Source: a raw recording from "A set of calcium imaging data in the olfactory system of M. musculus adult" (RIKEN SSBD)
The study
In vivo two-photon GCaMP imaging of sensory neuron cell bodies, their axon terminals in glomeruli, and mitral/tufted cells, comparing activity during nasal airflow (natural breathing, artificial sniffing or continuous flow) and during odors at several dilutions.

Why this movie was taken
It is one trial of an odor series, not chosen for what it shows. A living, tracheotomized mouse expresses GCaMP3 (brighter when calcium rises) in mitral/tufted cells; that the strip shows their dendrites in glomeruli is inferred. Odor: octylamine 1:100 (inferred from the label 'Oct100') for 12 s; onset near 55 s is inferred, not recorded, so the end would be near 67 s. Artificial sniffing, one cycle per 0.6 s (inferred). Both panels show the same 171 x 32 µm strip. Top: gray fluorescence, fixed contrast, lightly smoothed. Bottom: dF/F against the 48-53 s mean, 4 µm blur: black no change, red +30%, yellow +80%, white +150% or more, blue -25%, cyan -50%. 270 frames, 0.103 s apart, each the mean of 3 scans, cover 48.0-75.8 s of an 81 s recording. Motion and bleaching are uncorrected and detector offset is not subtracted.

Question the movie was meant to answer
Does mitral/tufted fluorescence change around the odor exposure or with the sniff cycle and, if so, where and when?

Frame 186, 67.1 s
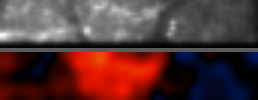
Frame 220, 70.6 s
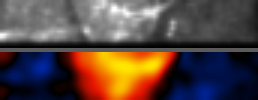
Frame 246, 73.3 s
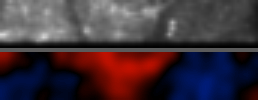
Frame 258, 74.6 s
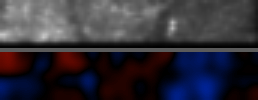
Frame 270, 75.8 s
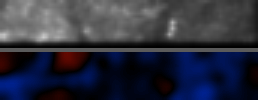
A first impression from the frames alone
After-odor response larger and much longer than the onset burst in the same glomerulus. The middle tufts burst to about 30% at 55.3 s and are near or below baseline within a second. From 67.0 s they climb to 80-90% in the core and take about eight seconds to return. The notes report 11.8-12.0 s between the two events in four trials whose onsets differ, which ties the second to the odor's end. The onset burst decays too quickly for slow sensor kinetics to explain the long tail. Odor-off responses are known; a glomerulus with a brief onset burst, re-timed pulses at near-zero mean, then a dominant off response is less usual. Release from inhibition, recovery of sensory axons from depolarization block as octylamine washes out, and a valve or flow artefact remain possible.

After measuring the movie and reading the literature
Glomerulus answers mainly when the odor stops
In four of four trials from one mouse given a smell lasting about 12 seconds, one relay point in the olfactory bulb brightened briefly when the smell seemed to start and two to three times more strongly, for several seconds, when it seemed to stop.

Three tests that the causal claim needs could not be run: blank trials, varied odor duration and sensory-axon recordings. What follows concerns one glomerulus in one mouse, four trials of one odor.

The observation holds in 4 of 4 trials. The middle glomerulus rises 24-37% at onset and falls by half within 0.2-0.3 s, then rises 69-95% near 67-68 s and decays over about eight seconds. The two events are 11.8-11.9 s apart and move together, though onset shifts by only half a second. That fits a 12 s exposure; the stimulus log is missing, so odor end is inferred. The onset burst may include light scattered from the left glomerulus, which would make the true contrast larger.

Processing is an unlikely cause. Motion is under a pixel, frames do not repeat, and few pixels saturate. The right glomerulus gives a larger signal in the same frames and decays twice as fast, so GCaMP3 is not the limit. Averaging three scans leaves about six samples per sniff. It limits fine timing but cannot turn the phase of one glomerulus while its neighbor stays near its own; three filters agree. Display smoothing limits the pixel maps to coarse patches, and bleaching cannot produce a rise.

Two further measurements bear on cause. In 4 of 4 trials the glomerulus' sniff pulses turn by about half a cycle three to five seconds into the odor and stay turned through the after-odor event; the left moves 5-41 degrees. The after-odor map matches late-odor sniff modulation (r 0.69-0.84) and not the onset burst. It opposes the early-odor map (r -0.51 to -0.72), beyond every baseline window in 3 of 4 trials. Across trials both relations weaken. True suppression of the mean is clear in only 2 of 4 trials, so it is not a general precondition.

I read this as odor-phased drive that is restrained during exposure and expressed as concentration falls. Whether the restraint is bulbar inhibition or sensory-axon block is untested. Persisting phase suits residual odor; uneven early change suits inhibition. A hand-over between mitral and tufted dendrites is possible, since these cells lock to near-opposite phases (PMC7378796), but no separable dendrites were seen.

Seconds-long off responses of mouse glomerular dendrites are in print (PMC13066794), and off cells that follow odor duration are known (PMC3578271). The reported finding is a clear case of a known kind. What is left as new is the persisting phase and the within-glomerulus map, not found in the passages read. The likely source paper, which concerns sniff phase, could not be opened and may plot part of this.

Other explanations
1. Sensory-axon block relieved at washout, ~35%. For: brief onset burst, little mean signal, fast second rise, near-linear tail, persisting odor phase. PMC6045664 discusses depolarization-induced sodium-channel inactivation limiting axon output at high concentration. Against: early change is uneven within one glomerulus, where shared input predicts a more uniform one; the left glomerulus does not rebound. Test (axon-terminal movie, dilutions) could not be run.
2. Release from bulbar inhibition or intrinsic rebound, ~45%. For: early-low pixels rebound most; PMC13066794 proposes release from inhibition. Against: a plain rebound on resting airflow drive predicts the resting phase, seen in 0 of 4 trials; mean suppression clear in only 2 of 4.
3. Hand-over between cell types, ~25% as a contributor to 1 or 2. For: tufted and mitral cells lock to near-opposite sniff phases (PMC7378796); off responses occasional in mitral cells, none in almost 1000 external tufted pairs (PMC4219419); onset and after-odor maps are unrelated. Against: all pixels in the region turned, with no separable opposed dendrites before odor. Cell type not labelled.
4. Valve, flow or solvent artefact, ~5-8%. Against: one of three glomeruli responds strongly and left phase is kept. For: small left bump in 2 of 4. No blank trial.
5. Late response at a fixed ~12 s from onset: <5%, not excluded because duration was not varied.
6. Motion, focus, bleaching, saturation, slow GCaMP3: excluded as main cause.
7. Arousal sniffing at offset (PMC3610170): unlikely if sniffing is artificial; 0.6 s rhythm kept.

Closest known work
NEAREST: PMC13066794 (passages opened): mouse mitral/tufted glomerular dendrites, 5 s odors, persistent OFF responses anticorrelated with ON across glomeruli; release from inhibition proposed. Same: dendritic, offset-driven, lasting seconds. Left as new: persisting turned sniff phase and the map within one glomerulus; neither was in the passages read.
PMC4219419 (passages opened): occasional off responses in mitral cell bodies, none in almost 1000 external tufted pairs; no sniff phase in passages read.
PMC3578271 (opened): juxtaglomerular OFF cells whose latency follows odor duration, the test missing here; interneurons, transient.
PMC7378796 (opened): opposite sniff phases of mitral and tufted cells and odor-evoked phase shift; no offset result in passages read.
PMC8059884 (opened): diverse glutamate input, some outlasting odor; mitral/tufted suppression nearly always accompanied by suppressed glutamate, which favors an input-side cause; no dominant off response in passages read.
PMC6397952 (opened): mitral/tufted cells signalling concentration decrements, independent of step duration; spikes, single-sniff scale.
PMC6045664 (opened): sensory axon output limit; no off rebound in passages read.
PMC5719977, PMC5890244, PMC3610170 (opened), PMC4585128 (opened, no match): no comparable result in passages read. Patterson et al. 2013 is cited in PMC8059884 but was not read.

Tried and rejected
Motion (at most 0.8 decoded px, about 0.5 um), repeated frames (none), saturation (under 0.05%): rejected. Slow indicator decay: rejected by the right glomerulus. Scattered light from the left: cannot explain the after-odor event or the phase turn but may inflate the onset burst. Filter choice for the phase: no effect. Resting brightness and a spatial gradient behind the map relations: removed, relations persist. Earlier brightness-only test: early-map correlations -0.68, -0.54, -0.33, -0.45 against baseline windows reaching -0.48, -0.43, -0.13, -0.38, the same direction. Pre-odor sniff map predicting the after-odor map: weak, 0.02-0.39. Pixels of opposite phase before odor: none. Mean suppression as a general precondition: fails in trial 9, marginal in 10.

